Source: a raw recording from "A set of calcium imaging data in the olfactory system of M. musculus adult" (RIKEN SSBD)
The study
In vivo two-photon GCaMP imaging at several levels of the adult mouse olfactory system (sensory neuron cell bodies, their axon terminals in glomeruli, mitral/tufted cells), comparing activity during nasal airflow and during odors at several dilutions.

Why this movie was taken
It is one recording of that collection, not chosen for what it shows. A living, tracheotomized mouse expresses the calcium sensor GCaMP3 in olfactory bulb mitral/tufted cells (dendrites in glomeruli, inferred). Odor: anisol 1:100 (from the file name); artificial sniffing, one cycle per 0.6 s (inferred). Stimulus times are not recorded; onset near 55 s is inferred from signal timing in sampled trials of the series, and the end is unknown. Both panels show the same 509 x 509 µm field, 1.99 µm per pixel. Left: fluorescence (gray). Right: dF/F against the mean of 48-53 s; black no change, red +30%, yellow +80%, white +150% or more, blue -25%, cyan -50%. 88 frames, 0.429 s apart, cover 39.9-77.3 s of an 81 s recording. Limits: 3-frame running mean, spatial blur, no motion or bleaching correction, detector offset not subtracted; single sniffs are not resolved, and fast flicker or banding may be aliasing.

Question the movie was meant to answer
Does mitral/tufted cell fluorescence change around the inferred odor time, and if so where, in which direction and for how long?

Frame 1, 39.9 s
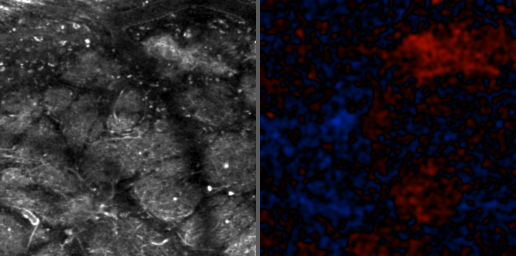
Mitral and tufted cells, the output neurons of the olfactory bulb, send dendritic tufts into glomeruli, seen here as rounded patches of textured neuropil, many about 50-130 µm across, separated by dark gaps that probably hold vessels and unlabelled cells. From other work, each glomerulus collects axons from sensory neurons sharing one odorant receptor. Their glutamate depolarizes the tufts, calcium enters through NMDA receptors and voltage-gated channels, and GCaMP3 brightens; local interneurons can suppress this drive. In other mice, spontaneous and airflow-evoked sensory firing keeps each glomerulus at its own basal calcium level [PMC13116878], so artificial sniffing may sustain activity before any odor. Anisol should therefore test which glomeruli gain or lose calcium on top of that background.

About 15 s before the inferred onset, the tufts are not uniformly at rest. One elongated glomerular region, already bright in raw fluorescence, sits about 10-20% above its 48-53 s level, and a large round glomerulus is more weakly raised, while a neighbouring group lies slightly below. Since the reference comes later, this means calcium in these territories will differ by then. The glomerulus-shaped borders favour local spontaneous or airflow-driven activity over uniform bleaching. This opening frame is noisier than the next ones, as if averaged over fewer scans, so the phase of a single sniff may exaggerate the differences. No odor response can be claimed yet.

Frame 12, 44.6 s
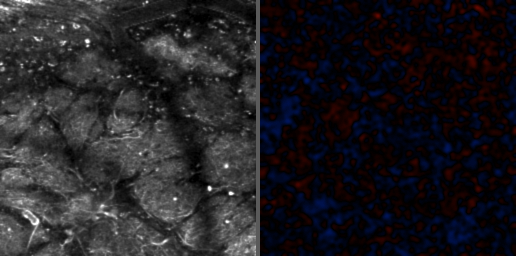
Before any inferred odor, the mitral and tufted cell tufts show small calcium fluctuations that differ between glomeruli and then settle. The elongated bright region loses most of its excess over about 3 s, but in steps: it weakens, partly recovers near 41.6 s, fades, and recovers faintly again near 43.3 s. The large round glomerulus is back near reference by 40.8 s, just as a round neighbour across the dark gap brightens briefly. A group beyond it stays modestly raised until about 43 s. By 44.6 s almost the whole field lies near its 48-53 s level.

Separate timing and glomerular borders weaken bleaching or common drift as explanations. The recoveries of the elongated region return about every 1.5 s, which is the period a 0.6 s sniff cycle would take on when sampled every 0.43 s. Its tufts are therefore probably driven sniff by sniff through airflow-sensitive sensory neurons, at a true rhythm the scan cannot show, while a slower component of that drive declines. Local fluctuations up to roughly 20% set the background an anisol response must exceed.

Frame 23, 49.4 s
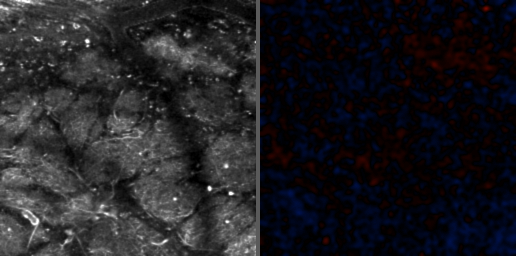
The mitral and tufted cell tufts show no sustained calcium change over these 5 s: synaptic drive and calcium removal stay roughly balanced in each glomerulus. Most of the field stays near its 48-53 s level. The elongated bright glomerular region is faintly raised around 47.6 s, slightly low at 48.5 s and faintly raised again at 49.4 s. A group at the opposite end of that side of the field is weakly raised at 45.5 s and slightly below reference by 49.4 s. These swings are only a few percent, so none counts as a separate event.

They keep the same period of about 1.5 s as before and the tissue holds its position, so they are better read as aliased, sniff-locked airflow input than as motion. Such a small residue fits a steady background drive in a few airflow-sensitive glomeruli. The quiet before 48 s is the more informative part, because later frames belong to the reference itself. The larger early excess in the elongated region has not returned, leaving a fairly steady baseline for the anisol test.

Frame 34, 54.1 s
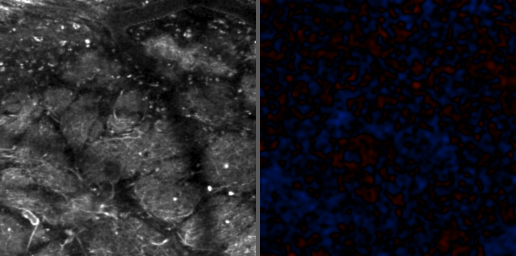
One glomerulus produces a brief calcium transient before the inferred odor, while the other mitral and tufted cell tufts stay near baseline. At 50.2 s a patch about 35-50 µm across rises by roughly 10-20%, in the glomerulus beside the one partly encircled by bright processes. It is still raised at 50.6 s, only a trace remains at 51.1 s, and by 51.9 s it is slightly below reference. Such a compact rise probably reflects a short burst of synaptic input or local spiking in tufts sharing that glomerulus, followed by calcium removal. Averaging over frames would blunt its true peak.

The slight deficit that persists there to 54.1 s need not mean inhibition, because the transient itself raised the 48-53 s reference. Elsewhere, weak swings, including those of the elongated bright region, reverse within about a second and fit the aliased sniff rhythm. At 54.1 s no glomerulus shows a sustained gain, so no anisol response is visible yet.

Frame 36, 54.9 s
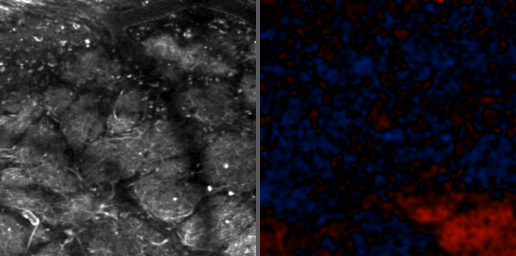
Mitral and tufted cells in a cluster of neighbouring glomeruli begin a calcium rise at about the inferred odor time, the first candidate anisol response. The large glomerulus at the corner of the field and a wedge of tufts beyond it gain roughly 10-15% by 54.9 s, and the near side of the adjacent round glomerulus gains a similar amount. The faint rise in that corner at 54.5 s is no larger than its earlier sniff-like swings.

Receptors tuned to anisol probably drive the sensory axons entering these glomeruli, and their glutamate opens the calcium routes described earlier. The gain grows toward the rows scanned last, even within the round glomerulus, whose far side is still at baseline. That pattern fits a response starting while this frame was being scanned, smeared slightly early by the running mean, so the corner's lead need not be a shorter neuronal latency. The rise is already broader than the transient at 50.2 s, but its size matches earlier spontaneous fluctuations, so persistence must decide. Much of the remaining field sits slightly below reference, too near the flicker to claim lateral inhibition.

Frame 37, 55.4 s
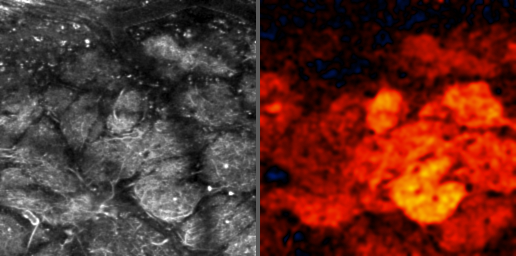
Mitral and tufted cells across much of the field now load with calcium almost together, making this the clearest candidate anisol response so far. Within one frame, the tufts of the round glomerulus beside the early corner one jump from near baseline to roughly 55-65% above it, and their raw fluorescence brightens too. The glomerulus encircled by bright processes follows at about 45-55% and one across the dark gap at about 40-50%; many others gain 20-40%, and the elongated bright region about 15-20%.

Graded, glomerulus-shaped gains suggest sensory axons of differing anisol sensitivity driving their own tufts, while spread between glomeruli through local circuits could add to it. The vessel-rich upper strip stays flat, weakening a gain or illumination change. At 1:100, broad recruitment is plausible, though a change in airflow could also contribute.

The early corner glomerulus roughly doubles its gain, to about 25%, but the round glomerulus has already overtaken it, so starting first in the scan does not mark it as the strongest responder. The wedge beyond it, at the extreme corner, does not grow further.

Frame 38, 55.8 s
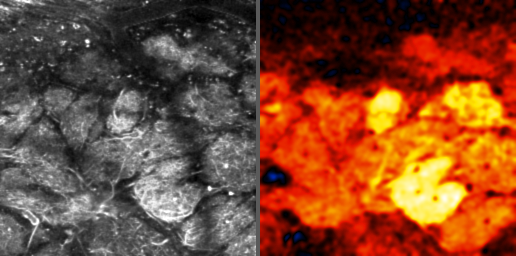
Mitral and tufted cells keep accumulating calcium faster than they clear it, so the candidate anisol response both strengthens and spreads. The tufts of the leading round glomerulus reach roughly 110-125% above baseline and brighten in raw fluorescence; those in the encircled glomerulus reach about 90-110%, and those across the dark gap about 70-90%. Much of the weaker, opposite side of the field climbs to 35-45%, so the ranking largely holds while nearly every glomerulus joins. This fits strong sensory input at 1:100, perhaps broadened by local excitation.

A thin process between the encircled and leading glomeruli gains about 70%, against about 50% beside it; it is probably a dendrite, and back-propagating spikes could carry calcium along it. The elongated bright region gains little more, and the vessel-rich strip stays flat.

One small patch at the field's edge remains slightly below reference amid rising neighbours. The tissue holds its position, so this is probably a real loss of background drive or local inhibition. The early corner glomerulus keeps climbing, to about 50%.

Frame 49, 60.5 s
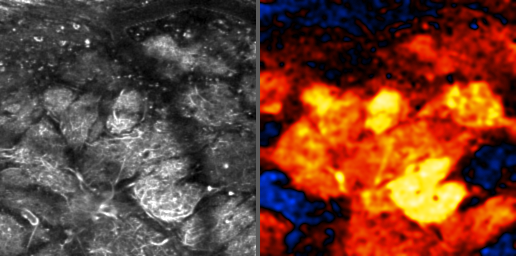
The mitral and tufted cell population now splits into glomeruli that hold their calcium gain and others that reverse into suppression. The response peaks near 56.2-57.1 s, when tufts of the leading and encircled glomeruli reach about 130-150% or more. They then decline slowly and remain roughly 90-120% up at 60.5 s. A small round glomerulus surges late, to about 110-140% by 56.7-58.0 s, and the elongated bright region joins late too, reaching about 40-60% at 57.1 s.

A large round glomerulus beside the leader, up about 60% at 56.2 s, nears baseline by 58.0 s and sits about 5-10% below it at 60.5 s. A group at the opposite edge, including the already low patch, sinks about 10-20% below reference after 57.5 s, and the wedge of tufts at the extreme corner, barely recruited before, loses about 10%. The first two also dim in raw fluorescence in a steady field, which excludes motion. Interneurons driven by active glomeruli may suppress these tufts, or their airflow-sustained input may fall: where glutamate and calcium were imaged together, suppressed tufts nearly always lost glutamate as well, leaving little evidence for direct lateral inhibition [PMC8059884].

The vessel-rich strip's loss of a few percent is more diffuse, possibly bleaching or haemodynamic.

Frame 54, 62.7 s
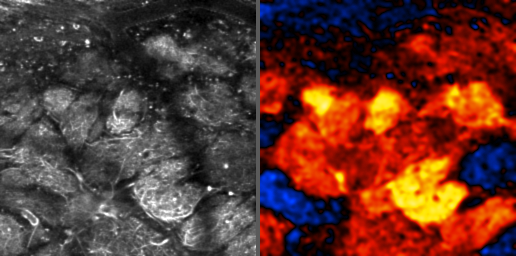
The mitral and tufted cell population is sharpening its response: strongly driven tufts mostly keep their calcium, while weaker ones lose proportionally more. The leading glomerulus eases from about 100-120% to 75-90% above baseline, the encircled one falls similarly, and the small late-surging one still holds about 80-95%. The neuropil between the leader and the encircled glomerulus drops from about 50% to 25-30%, and a compact patch beside the dark gap falls from about 25% to 10%. The thin process, probably a dendrite, fades toward its surroundings.

GCaMP3 fluorescence clears within about a second once calcium falls (decay rates of 1-5 per second [PMC4630588]), so such slow decline implies continuing drive, probably with receptor adaptation or growing inhibition. Unequal losses argue against bleaching alone.

The suppressed round glomerulus deepens from about 5% to 10% below reference and the group at the opposite edge from about 10% to 15%, and the low signal now fills them more evenly. Suppression is therefore sustained and still growing, whether through persistent inhibition or a continuing loss of background input, although the frames show neither interneurons nor axons.

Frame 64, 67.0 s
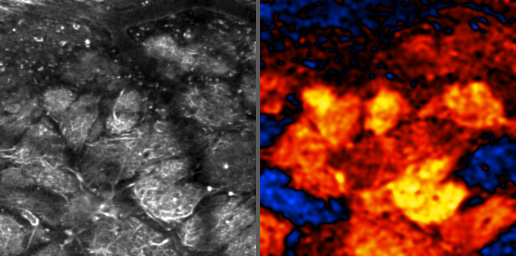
The mitral and tufted cell population holds a patterned plateau, with calcium entry nearly matching removal in the driven tufts. The leading glomerulus ripples by several percent about every 1.5 s, the aliased sniff rhythm seen at baseline, and otherwise stays near 75-90% to 67.0 s. The encircled and small late-surging glomeruli also remain strong, at about 60-90%. Such persistence, roughly 12 s after onset, suggests continuing, sniff-driven sensory input with slow adaptation, although odor offset is unrecorded.

At 67.0 s the glomerulus at the field's edge below the leader doubles its gain, from about 17-25% to 35-50%. Renewed input or local release from inhibition is possible, but it is only one frame. The glomerulus touching the small late-surging one also rises, from about 35% to 45%, but its plateau has swung by that much at the sniff rhythm, so this step means less.

Suppression persists in both groups without further deepening: the large round glomerulus stays about 10% low and the opposite-edge group about 15%. Whatever withholds calcium there, inhibition or lost background drive, has therefore reached its own steady level alongside the excitatory plateau.

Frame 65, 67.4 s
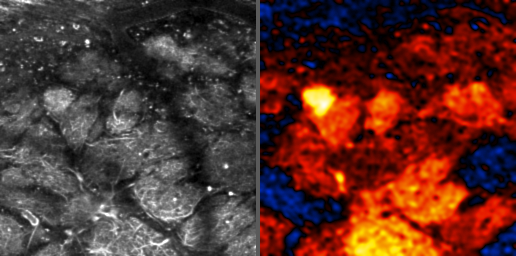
The mitral and tufted cell population abruptly leaves its plateau, with most driven tufts losing calcium while a few glomeruli gain it. The leading glomerulus drops from about 75-90% to 45-60% above baseline. The encircled glomerulus and one across the dark gap also fall, to roughly 35-55%, and a broad group of weaker tufts fades too. Such a shared loss within one frame probably marks falling sensory drive, perhaps odor offset, though that time is unrecorded.

Meanwhile the small late-surging glomerulus jumps from about 70-90% to 100-125%, the edge glomerulus below the leader reaches 60-80%, and a third glomerulus, cut by the field's edge beyond the one across the dark gap, rises from below 10% to about 20-25%. The first two clearly brighten in raw fluorescence. These opposite changes argue against motion or illumination. The gains may be off-responses, with tufts rebounding as inhibition lifts. Their receptors may instead be so strongly driven that the sensory neurons fall silent, a depolarization-induced silencing known in these cells [PMC7198493], and fire again as the odor thins.

Both suppressed groups remain below baseline, but the opposite-edge group already recovers from about 15% to 9% below, so suppression starts to lift there as the shared drive falls.

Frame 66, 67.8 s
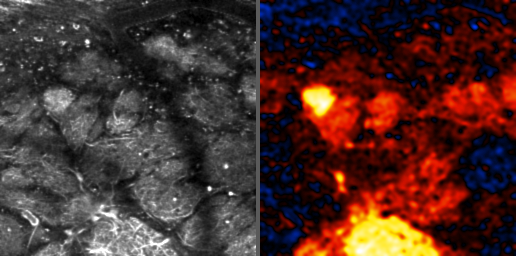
Most driven tufts keep losing calcium, which strengthens the reading that sensory drive collapsed near 67 s, probably at odor offset. The leading glomerulus falls from about 45-60% to 20-30% above baseline, and the encircled glomerulus and the one across the dark gap also weaken. The early corner glomerulus returns almost to reference. A loss this fast, after a plateau of about 10 s, suggests that input, not GCaMP3 kinetics, had sustained the signal.

The edge glomerulus below the leader instead climbs to about 100-120% and its processes brighten in raw fluorescence, the third glomerulus at the field's edge reaches about 30-40%, and the small late-surging one merely holds its gain. An off-response, through rebound or lifted inhibition, is plausible, but sensory neurons recovering from overdrive or receptors with delayed input remain possible.

The opposite-edge group climbs to within 1-2% of reference, its deficit broken into patches, so suppression there lifts as fast as the excitation collapses. The large round glomerulus stays about 5-10% low. Recovery from suppression thus also differs locally, which argues for separate local causes rather than one field-wide inhibition.

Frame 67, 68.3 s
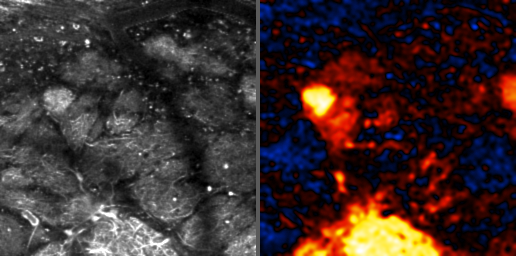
Mitral and tufted cells in the previously driven glomeruli now nearly finish clearing their calcium, so the anisol plateau has collapsed within about 1.5 s. The leading glomerulus falls from about 20-30% to 10-20% above baseline, keeping its excess mainly in thread-like processes, probably dendrites that clear calcium more slowly or still spike. The encircled glomerulus fades likewise, and the one across the dark gap is almost at reference. This decay is compatible with GCaMP3 dimming after its drive stops, supporting odor offset.

The edge glomerulus below the leader and the small late-surging one instead hold about 105-130%, and the third, at the field's edge, peaks near 40-50%. Their calcium entry must therefore continue, so their off-response or delayed input outlasts the shared drive.

Suppression changes place rather than simply persisting. The opposite-edge group reaches reference, and the wedge at the extreme corner crosses from deficit to a small gain, so their suppression ends with the excitation. The tufts beside the opposite-edge group, about 30% up at 67.0 s, sink about 10% below reference instead. That undershoot probably reflects adapted sensory input or lingering inhibition in tufts that had been excited. Only the large round glomerulus stays about 5-10% low throughout.

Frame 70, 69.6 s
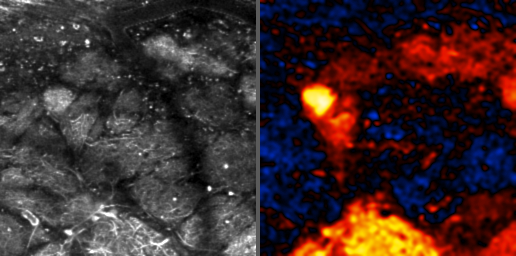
Mitral and tufted cells now enter a post-plateau phase in which calcium moves to different glomeruli. Tufts of the elongated bright region, which had fallen almost to reference at 68.3 s, rise again by 68.7 s and hold roughly 20-25% above baseline from 69.1 s, across neighbouring neuropil as well. The wedge of tufts at the extreme corner, suppressed during the plateau, climbs to about 25-30%, while the early corner glomerulus beside it is raised by less than 10%. Release from inhibition or delayed sensory input could drive both, but the elongated region showed a similar excess at 39.9 s, so returning airflow-driven or spontaneous activity is equally plausible.

The leading glomerulus meanwhile clears its calcium and dips slightly below reference in patches, with a short process still raised; the encircled one also reaches baseline. An undershoot would fit lingering inhibition or adapted input, but it is small. The small late-surging glomerulus largely holds its gain, whereas the edge glomerulus below the leader declines to about 65-80%, so these two late responses probably have separate drives. The large round glomerulus stays suppressed, and a deficit of about 5-10% returns to the opposite-edge group, now shared with the tufts beside it over a wider area.

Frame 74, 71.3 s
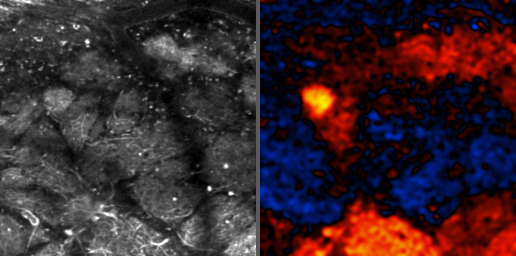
The late responders now lose calcium on separate schedules, while glomeruli that have cleared their anisol load sink below baseline. Tufts of the edge glomerulus below the leader fall steadily from about 65-80% to 40-50% above reference, dimming in raw fluorescence too. The small late-surging glomerulus holds about 95-120% until roughly 69.6 s, then falls to about 60-75%, and the third late responder, at the field's edge, fades from about 30-40% to 15%. A decline lasting seconds suggests that their late drive is fading gradually, unlike the earlier abrupt collapse.

The leading glomerulus shifts from a patchy dip to a more continuous deficit of about 7-13%, joining the groups already low and much of the neuropil between. Lingering inhibition, or adapted sensory neurons responding less to airflow, could lower background calcium: after longer odor exposure in other mice, glomerular habituation arose in the sensory neurons rather than at their synapses [PMC4585128]. Bleaching may add to it.

The elongated bright region stays about 20-30% up, so the deficit is not a field-wide signal loss. That persistence fits sustained airflow-driven or spontaneous input, or release from inhibition, better than a brief rebound.

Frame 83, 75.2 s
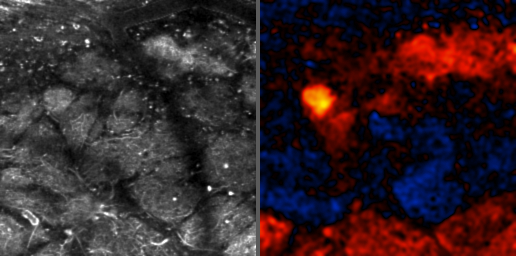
The mitral and tufted cell population is settling into a slow, mixed recovery rather than returning together to its pre-odor state. Tufts of the edge glomerulus below the leader continue clearing calcium, falling from about 40-50% to 15-20% above baseline. The small late-surging glomerulus instead stays near 50-70%, so its easing has stalled and it probably still receives its own drive. Tufts touching it dip to about 13%, climb to roughly 25-35% around 73.0-74.3 s, then fade to about 15-25%.

A corner glomerulus beside the opposite-edge group rises over about 2 s, from about 5% to 20-30%, and stays up. Delayed input, local release from inhibition or returning airflow-driven activity could explain this.

Suppression lifts unevenly. The large round glomerulus and part of the opposite-edge group move toward baseline, to about 5% below it, whereas the leader keeps a sharply bounded deficit of about 8-13%. That its border matches the glomerulus favours lingering inhibition or sensory adaptation over bleaching. The elongated bright region remains about 20-30% raised.

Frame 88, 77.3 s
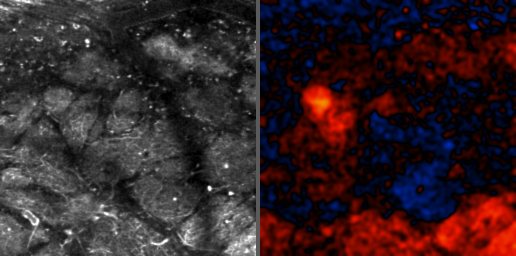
Mitral and tufted cells have still not returned together to baseline: the late excitation redistributes while suppression keeps lifting. Tufts of the small late-surging glomerulus lose calcium gradually, from about 55% to 35-45% above reference, so their own drive is probably waning. Tufts touching it fade to about 5% by 76.4 s, then rebound to about 20%.

At 77.3 s the elongated bright region falls abruptly from about 18% to 8%, while the early corner glomerulus rises from about 14% to 26% and the wedge beyond it from 17% to 30%. This closing frame is noisier than those before it, as if averaged over fewer scans, so it suppresses sniff-by-sniff swings less. The two corner territories step up and the elongated region down, as each one's aliased sniff rhythm predicts for this moment. The step therefore probably shows opposite sniff phases of airflow-driven glomeruli, not a lasting shift of input.

Much of the opposite-edge group and the large round glomerulus are near reference, while the leader remains about 7-11% low, so inhibition or sensory adaptation has eased there little. Circuit activity therefore remains altered about 10 s after the main plateau collapsed.

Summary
Mitral and tufted cells receive sensory axon input in glomeruli, and GCaMP3 reports the resulting calcium in their tufts. From other work, each glomerulus serves one receptor type and interneurons shape its output. From 39.9 to 54.1 s, individual glomeruli fluctuated by up to roughly 20%, partly at a 1.5 s period expected from aliased sniffing, without a shared response. Calcium began rising near 54.9 s, spread across most glomeruli by 55.8 s and peaked near 56.2-57.1 s, when the leading and encircled glomeruli reached about 130-150% or more. By 58 s some weaker tufts had reversed, and a large round glomerulus, an opposite-edge group and an extreme-corner wedge stayed below baseline. Driven tufts held a slowly declining plateau until about 67 s, then lost most of their calcium by 68.3 s, probably because sensory drive fell. Three glomeruli instead surged, to about 105-130% in two and 40-50% in the third, and declined separately. The opposite-edge and corner deficits ended with the plateau, while previously excited tufts, including the leader, sank below baseline. By 77.3 s recovery remained incomplete.

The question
Yes: fluorescence changes strongly, in both directions, in glomerulus-shaped territories. Increases begin at 54.9-55.4 s; most last about 12 s and collapse between 67.0 and 68.3 s. Decreases of about 5-10% in the large round glomerulus and extreme corner, and 10-20% in the opposite-edge group, appear from 57.5-58.8 s. The opposite-edge group returns to reference at 68.3 s, as neighbouring tufts dip about 10%, and is low again by 70-71 s; the large round glomerulus recovers only by about 77 s. Late gains, from about 67 s, continue to the end in some glomeruli. All sizes are probably underestimates, because the detector offset was not subtracted. The frames at 54.9, 62.7, 68.3 and 77.3 s show this sequence. Two other trials of this field repeat the excitation, the collapse near 67 s, the late surges and the shift of suppression; the extreme-corner deficit appears in only one of them. The movie answers where, direction and duration clearly, but attribution to anisol only partly: stimulus times are unrecorded, and none of these trials is an airflow-only comparison.

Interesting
1. Three glomeruli surge as the shared plateau collapses (67.0-68.3 s). The small one was already active, while the other two had peaked early and faded. Lifted inhibition, rebound, delayed receptor input, or sensory neurons recovering from depolarization-induced silencing [PMC7198493] could explain this. I am confident of the event, not its cause. Recorded odor timing, varied durations, which have identified true off-responses in other bulb cells [PMC3578271], and simultaneous axon-terminal imaging would separate these.

2. Some tufts first gain calcium, then fall below baseline beside a strongly active glomerulus (56.2-58.8 s). Inhibition between glomeruli grows with excitation in one awake-mouse study and its model [PMC11908152], but in another, suppressed tufts nearly always lost glutamate input too [PMC8059884], which fits reduced airflow-sustained drive. Confidence in the cause is low to moderate. Imaging glutamate and calcium together, blocking GABA receptors locally, and stopping airflow would test it.

3. The leading glomerulus goes from strongest response to a bounded deficit of about 7-13% (71.3-77.3 s). Sensory adaptation or lingering inhibition could reduce its answer to airflow; peripheral adaptation explained habituation after longer odor exposure elsewhere [PMC4585128]. Confidence is moderate, because bleaching may contribute. Air-only trials and test odor pulses at different delays, imaged in axons and tufts, would show where the reduction arises.

